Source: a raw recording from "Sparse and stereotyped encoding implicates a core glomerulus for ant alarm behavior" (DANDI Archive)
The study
The authors image odour-evoked calcium signals in the antennal lobe, the brain's first smell centre, of living clonal raider ants (Ooceraea biroi). They ask how alarm pheromones are represented across its glomeruli and how alike this is between individuals.

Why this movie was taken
It is one of many recordings in which ants received alarm pheromones, general odorants or paraffin oil (negative control). Here a worker, 98-104 days into adulthood, received 12% 6-methyl-5-hepten-2-one, an alarm pheromone, from 2.3 to 7.3 s. Olfactory sensory neurons express GCaMP6s (brighter when calcium rises); their axons end in the glomeruli. Right antennal lobe, two-photon; stated orientation is up lateral, right anterior, but the picture may be rotated or mirrored. Left panel: fluorescence, dim planes brightened. Right panel: largest dF/F among planes against the first two volumes, black 0% or less to white +398%; falls are not shown, and movement or depth drift can cause speckle, patches or bright edges. Both project 8 of 33 planes (35-140 µm deep, 15 µm apart), so depths overlap and tissue between planes is missed. Sideways movement was corrected; bleaching was not. 40 volumes, about 1.2 s apart, 0 to 47.18 s; 0.385 µm per pixel.

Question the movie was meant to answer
Does fluorescence in the antennal lobe change around the odour pulse and, if so, where, when and for how long?

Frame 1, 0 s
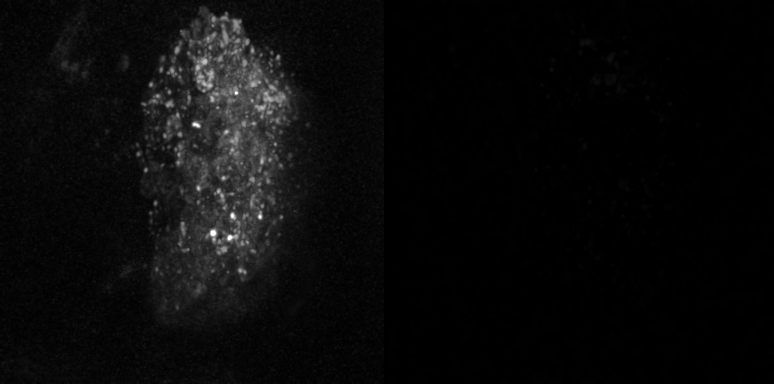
The antennal lobe of this worker ant is at rest, with its sensory axons holding baseline calcium 2.3 s before the alarm pheromone arrives. Olfactory sensory neurons in the antenna carry odorant receptors that open ion channels when an odorant binds, and their spikes travel along the antennal nerve to this lobe. In insects generally, axons from neurons with the same receptor converge on one glomerulus, where they release transmitter onto projection neurons and local interneurons; clonal raider ants have about 500 glomeruli. Only the sensory neurons carry GCaMP6s here, so a brighter glomerulus would report calcium entering their terminals, the input to the lobe rather than its output.

The resting GCaMP6s signal fills an elongated lobe of packed neuropil, sharply set off from the dark tissue around it. Individual glomeruli are hard to separate because depths overlap. The many small bright spots could be axon swellings, bundled fibres or autofluorescent granules; brightness alone does not show that they are active. The dF/F map is almost black, as expected because this volume is half of its own baseline, so the faint patches are probably noise or slight movement. The pulse will test whether 6-methyl-5-hepten-2-one recruits few glomeruli or many, and for how long.

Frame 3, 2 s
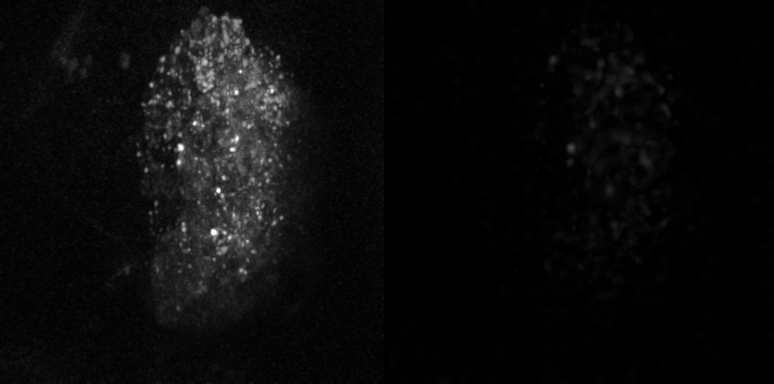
The sensory axons show no clear odour response yet, although this volume begins at about 2.4 s, just after the valve opens. Odorant still has to travel to the antenna, enter the sensilla and drive spikes, and GCaMP6s takes a few hundred milliseconds to brighten, so at most the first moments of a response could be caught here.

Faint dF/F does appear across much of the lobe, but as scattered specks, arcs and soft patches rather than one or a few filled glomeruli. In the fluorescence, a pair of spots near one long edge brightens while other bright spots fade or vanish. Gain and loss together fit the brain shifting slightly in depth, perhaps from muscle contraction or haemolymph pumping, better than calcium entry, which should brighten whole glomeruli in place. This is also the first volume outside the baseline, so some rise in noise is expected. A weak early calcium rise beneath the shift cannot be excluded; a real one should grow in fixed glomeruli during the pulse.

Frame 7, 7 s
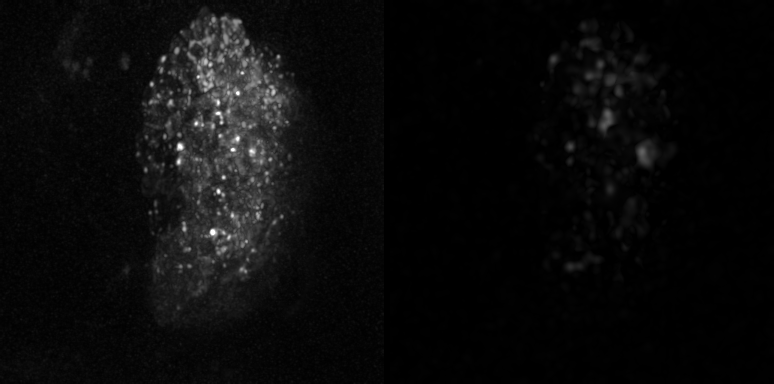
Two patches of sensory-axon neuropil brighten during the pulse, making them the first candidates for an odour response. The central patch, about 6 µm across, is faint at about 3.6 s, more than doubles to about 115% by 6 s and has eased slightly by 7 s. Most scattered specks jumped by 3.6 s and then held level, as a lasting displacement would, so the central patch's continued climb favours calcium entering axons that fire while 6-methyl-5-hepten-2-one stays on their receptors. Its compact, fibre-like bright spots could still be tissue moving into focus.

The second patch, near the lobe's stated anterior edge, is only a dim ring at 6 s, and its raw fluorescence first rises clearly at 7 s, as the pulse ends. That is late for direct receptor input. Slow odour delivery or slow recruitment is possible, but so is tissue moving into focus.

Most neuropil stays dim, so any recruitment is sparse. Calcium should fall back as the odour clears; a depth shift could persist.

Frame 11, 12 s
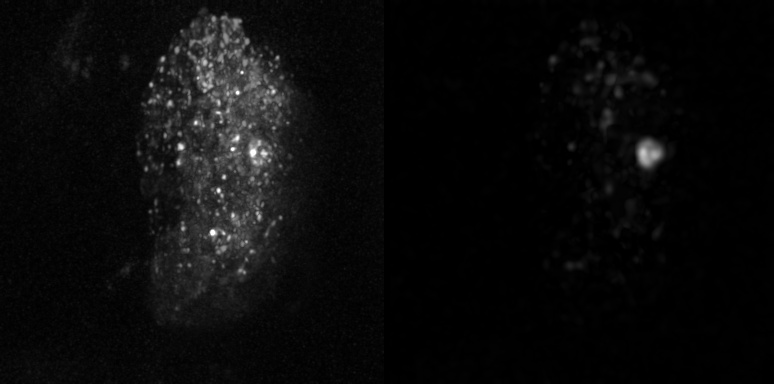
One glomerulus-like unit near the stated anterior edge keeps gaining calcium after the valve closes, making it the strongest candidate for a response to 6-methyl-5-hepten-2-one. Its axon terminals brighten at every volume from 7 to 12 s, with smaller steps toward the end, filling a compact, lobed patch that stays in place. The same site brightens in the raw fluorescence. Meanwhile the central patch and many specks weaken, so my earlier suggestion that tissue moved into focus now looks less likely for the anterior site, though a local shift is not ruled out.

GCaMP6s' slow decay could prolong a signal but not keep raising it for 5 s, so calcium is probably still entering. Odorant lingering in the airflow or sensilla could keep these neurons firing; release from presynaptic inhibition is another guess. The central patch's fading fits either a weak response ending or tissue settling back. Strong input remains confined to this one site in the sampled planes.

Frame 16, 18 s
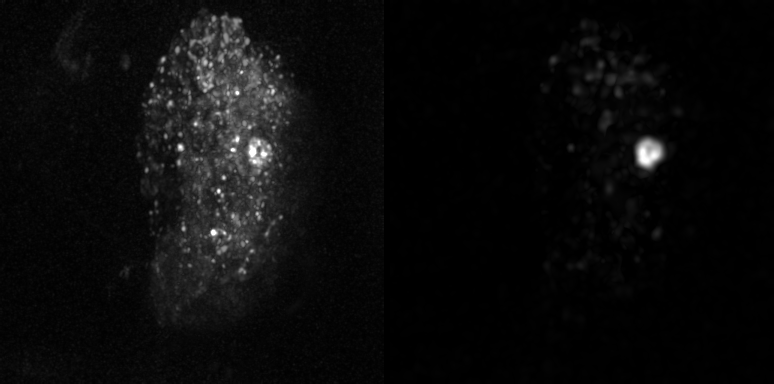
The glomerulus-like unit near the stated anterior edge gains still more calcium, so its sensory axons are probably still being driven more than 10 s after the valve closed. After a brief dip and change of outline at 13 s, likely movement because specks elsewhere change too, its dF/F climbs through 15 and 16 s to near the top of the scale by 17-18 s. The slowing I saw before 12 s was therefore not a plateau.

The raw fluorescence rises at the same place, where bright spots ringed around darker gaps now fill a rounded unit about 10 µm across, as expected if axon terminals cluster within one glomerulus. The rest of the lobe stays weak and patchy and the central patch fades slightly, so a whole-lobe depth shift explains this poorly.

So slow a climb is unlike a brief reply to a 5 s pulse, but in fruit flies some sensory axons give prolonged or off-responses [PMC5960692]. In another recording of this ant with the same dose, a unit at the same site also brightens from the pulse and climbs long after it. That makes unrelated spontaneous firing less likely, though lingering odorant, an off-response or a reaction to the air switching all remain possible.

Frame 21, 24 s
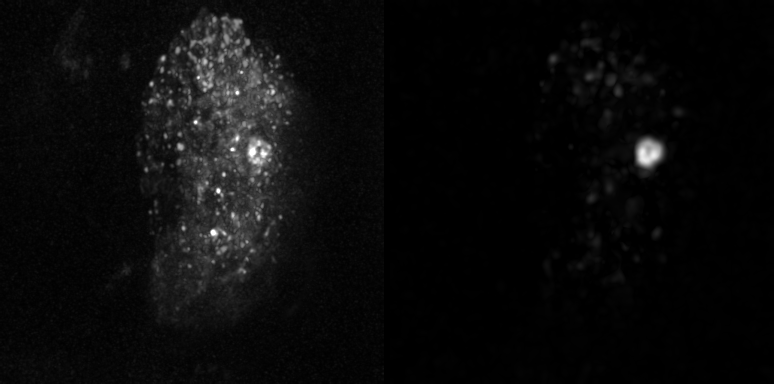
The anterior glomerulus-like unit has stopped gaining calcium and is beginning to lose it, so entry into its sensory terminals now roughly matches, then falls just below, removal by pumps and buffers. Its dF/F stays near the top of the scale through 19-21 s, then dims gradually to 24 s, by about a tenth, without changing place or outline. GCaMP6s usually decays within a few seconds once calcium falls, so a decline this shallow suggests that the axons are still firing, though at a falling rate; slow calcium clearance could also contribute, and bleaching could account for part of the loss.

As the signal eases, a bright rim around a dimmer middle shows more clearly. In honeybees, sensory terminals concentrate in a glomerulus's outer layer; a similar arrangement is a guess here.

A much smaller spot, about 28 µm from the unit and dark until now, first brightens at 24 s in both dF/F and raw fluorescence. A second group of axons may be starting to fire, but so late a start has no clear tie to the pulse. Neighbouring neuropil otherwise shows no comparable rise. A rise and slow fall in the main unit fits prolonged activation better than lasting displacement, but its cause remains unsettled.

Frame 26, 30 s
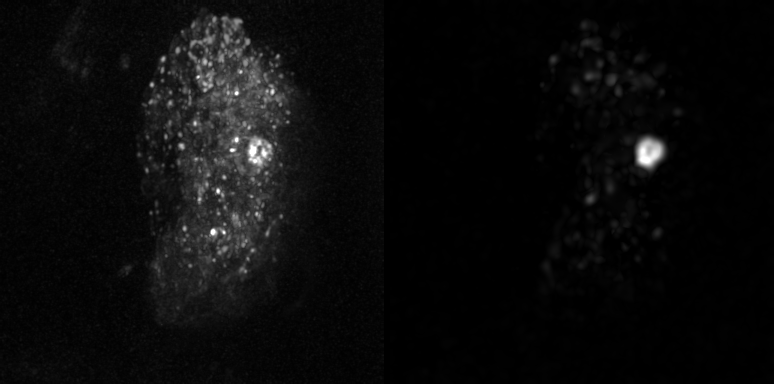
The anterior glomerulus-like unit regains calcium instead of continuing to empty, so its sensory terminals are still receiving input more than 20 s after the valve closed. Its dF/F rises modestly from 25 to 29 s and then holds to 30 s, in the same place, while the raw fluorescence recovers too. The dip at 24 s was therefore only a temporary sag. Slow clearance or indicator decay cannot produce a renewed rise, and bleaching would work against one.

The gain is uneven, strongest along one side of the rim, where it nears the top of the scale. Some axon terminals may be more strongly driven, but a slight tilt or depth shift could do the same.

The small spot that began at 24 s reaches about 100% by 27-29 s, spreading along a thin, branched shape, and has dimmed to about 75% by 30 s. Calcium moving through one small axon arbour would fit, though fibres entering the focal plane could mimic it. The central patch, about 33 µm away, keeps fading instead. Strong, lasting input remains confined to one unit. Such persistence could come from lingering odorant or self-sustained firing, both guesses.

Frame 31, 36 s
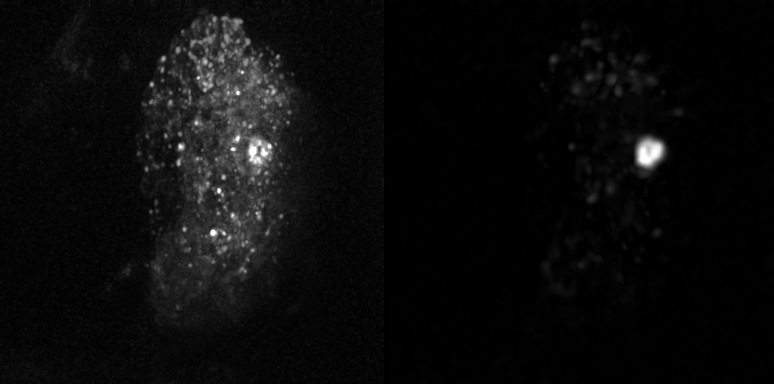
The anterior glomerulus-like unit keeps its calcium high nearly 30 s after the valve closed, so entry into its sensory terminals still roughly balances removal. Its dF/F stays near the top of the scale from 31 to 36 s without a sustained fall, and the raw fluorescence remains bright. Saturation of the display could hide small further gains.

The opposite side of the rim brightens until the strong signal wraps around a dimmer core. This weakens my suggestion that one subset of terminals is more strongly driven: the input now looks shared around the unit, though a small tilt could also even it out.

A faint crescent along one side of the unit, already present at 24 s, is slightly clearer from about 31 s. It has brightened broadly in step with the unit since about 10 s, so it is more likely part of the same glomerulus at another depth, or blurred light from it, than an independently recruited neighbour.

The small branched spot fades to about half its peak, and the central patch is back near its baseline. These axons lose calcium within seconds to tens of seconds while the anterior unit does not, so its persistence is local, and what sustains it remains unresolved.

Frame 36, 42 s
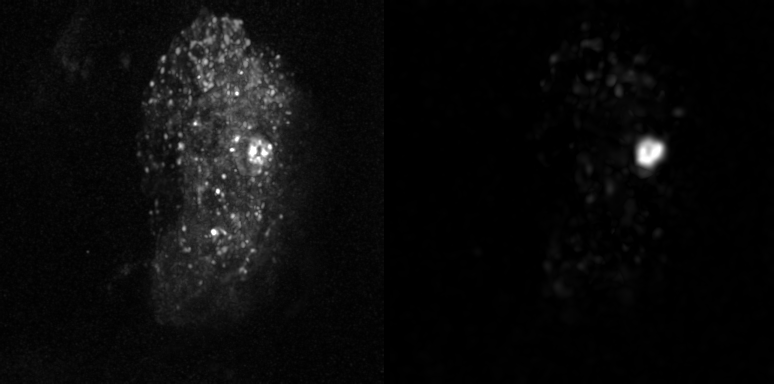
The anterior glomerulus-like unit holds its high-calcium state, now about 35 s after the valve closed, and even gains slightly. Its dF/F reaches its highest level of the recording so far at 39-41 s, a few percent above the level at 36 s, then returns to that level at 42 s, with the same place, outline and bright rim around a dimmer core. The raw fluorescence makes the same small rise and return, while bleaching would have lowered it. Calcium entry into the sensory terminals probably still matches removal. In fruit flies, calcium in sensory axon terminals can stay high while an odour persists even though firing at the antenna adapts [PMC6581506], so a plateau alone does not show that spiking is constant. GCaMP6s near saturation, or clipping at the top of the display, could also hide modest changes in firing.

The faint crescent beside the unit neither grows nor spreads, so it gives no support for recruitment of a neighbour. The small branched spot keeps fading. Elsewhere, many of the weak patches stay in place with only slight flicker, which fits a small lasting offset from the baseline position at least as well as activity. The cause of the plateau remains unresolved.

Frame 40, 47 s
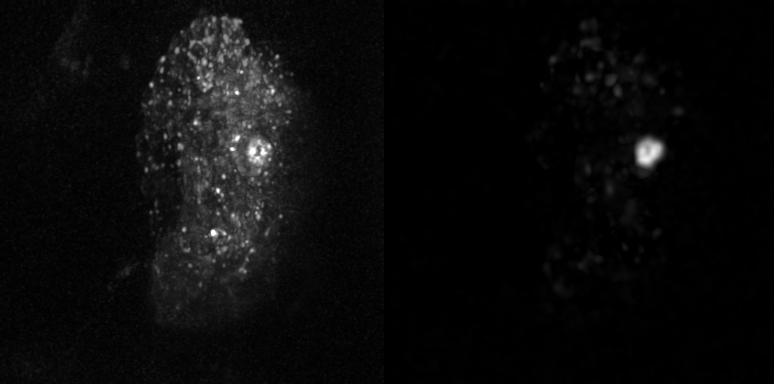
The anterior glomerulus-like unit still holds high calcium when the recording ends, about 40 s after the valve closed, though its sensory terminals may be starting to lose some. Its dF/F drops at 44 s, partly recovers by 46 s and falls again at 47 s all around the rim, to about four-fifths of its 39-41 s peak and its lowest since about 16 s, while place and outline stay fixed. Calcium entry may be slipping below removal. Bleaching is too slow to explain the loss, since the rest of the lobe dims by only about 2%, but a small focus shift could contribute, and the 24 s sag reversed, so this is not yet a lasting decline.

The crescent and many weak patches elsewhere persist without growing, so strong input never visibly spread in the sampled planes.

Overall, one unit brightened from the end of the pulse, peaked well after it and never returned to baseline. Another recording of this ant with the same dose shows a strong, lasting rise at the same site, which favours an odour-triggered response over spontaneous firing. Paraffin oil controls in this ant are still needed to separate the odorant from the air switching, and measuring the odour would test whether it lingers.

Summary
Olfactory sensory neurons carry odour signals from the antenna to the antennal lobe. In insects generally, axons sharing a receptor converge on one glomerulus. GCaMP6s here reports calcium in these axons, the lobe's input. At 0 s the axons held resting calcium. From 2.4 s, scattered specks and soft patches appeared while other spots faded, which fits slight lasting movement better than activity. A small central patch rose from about 3.6 s, peaked near 115% at 6 s and faded smoothly to near baseline by about 35 s, a course more like a calcium response than the specks' step. One glomerulus-like unit, about 10 µm across near the stated anterior edge, was a dim ring at 6 s and filled in by 7 s, as the pulse ended. Its calcium rose to near the top of the scale by 17-18 s, sagged by 24 s, recovered by 29 s, peaked at 39-41 s and eased by 47 s. Calcium was therefore probably still entering its terminals long after the valve closed. A small branched spot elsewhere lit up at 24 s, peaked at 27-29 s and faded. Strong input never visibly spread.

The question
Yes for where and when, partly for how long. Fluorescence clearly changes in one compact unit near the stated anterior edge: absent at 0 s, dim at 6 s, clear from 7 s, near the top of the scale by 17-18 s and still strong at 47 s. It brightens in place in both raw fluorescence and dF/F, which movement alone explains poorly. Its start is bracketed near the end of the pulse, but its full duration is unknown because recording stops first. The central patch is a probable, weaker response during the pulse, but another recording of this ant at the same dose did not repeat it. That recording did repeat the anterior unit's strong, lasting rise, and at 0.75% a unit at the matching site rose later and more weakly. An odour-triggered response is therefore likely. It is not proven, because no paraffin oil recording was compared, and tissue between planes is missed.

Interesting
1. The unit's calcium climbs for over 10 s, then stays high about 40 s after the valve closed. Two other ants given the same dose also show a slow, lasting rise in a similarly placed unit, whereas in another ant given 3% 4-methyl-3-heptanone a rise there fell back within about 20 s. Lingering odorant, self-sustained firing or slow calcium clearance could explain this. The persistence is fairly certain, its cause is not. Measure odour at the antenna, record sensory spikes, and image longer with blank trials.

2. The unit is brighter around its rim than in its core. Sensory terminals may concentrate in an outer layer, as in honeybees. I am moderately sure of the pattern but not its meaning, since overlapping depths or higher core baseline could produce it. Label sensory axons and projection neurons together and image at finer depth steps.

3. A small branched spot lights up at 24 s, about 17 s after the valve closed, then fades while the main unit stays high. It could be spontaneous firing in one axon arbour, late recruitment, or fibres moving into focus. The same-dose recording shows no such rise at that site, so confidence is low. Add a calcium-insensitive marker and record blank trials to see how often such events occur.

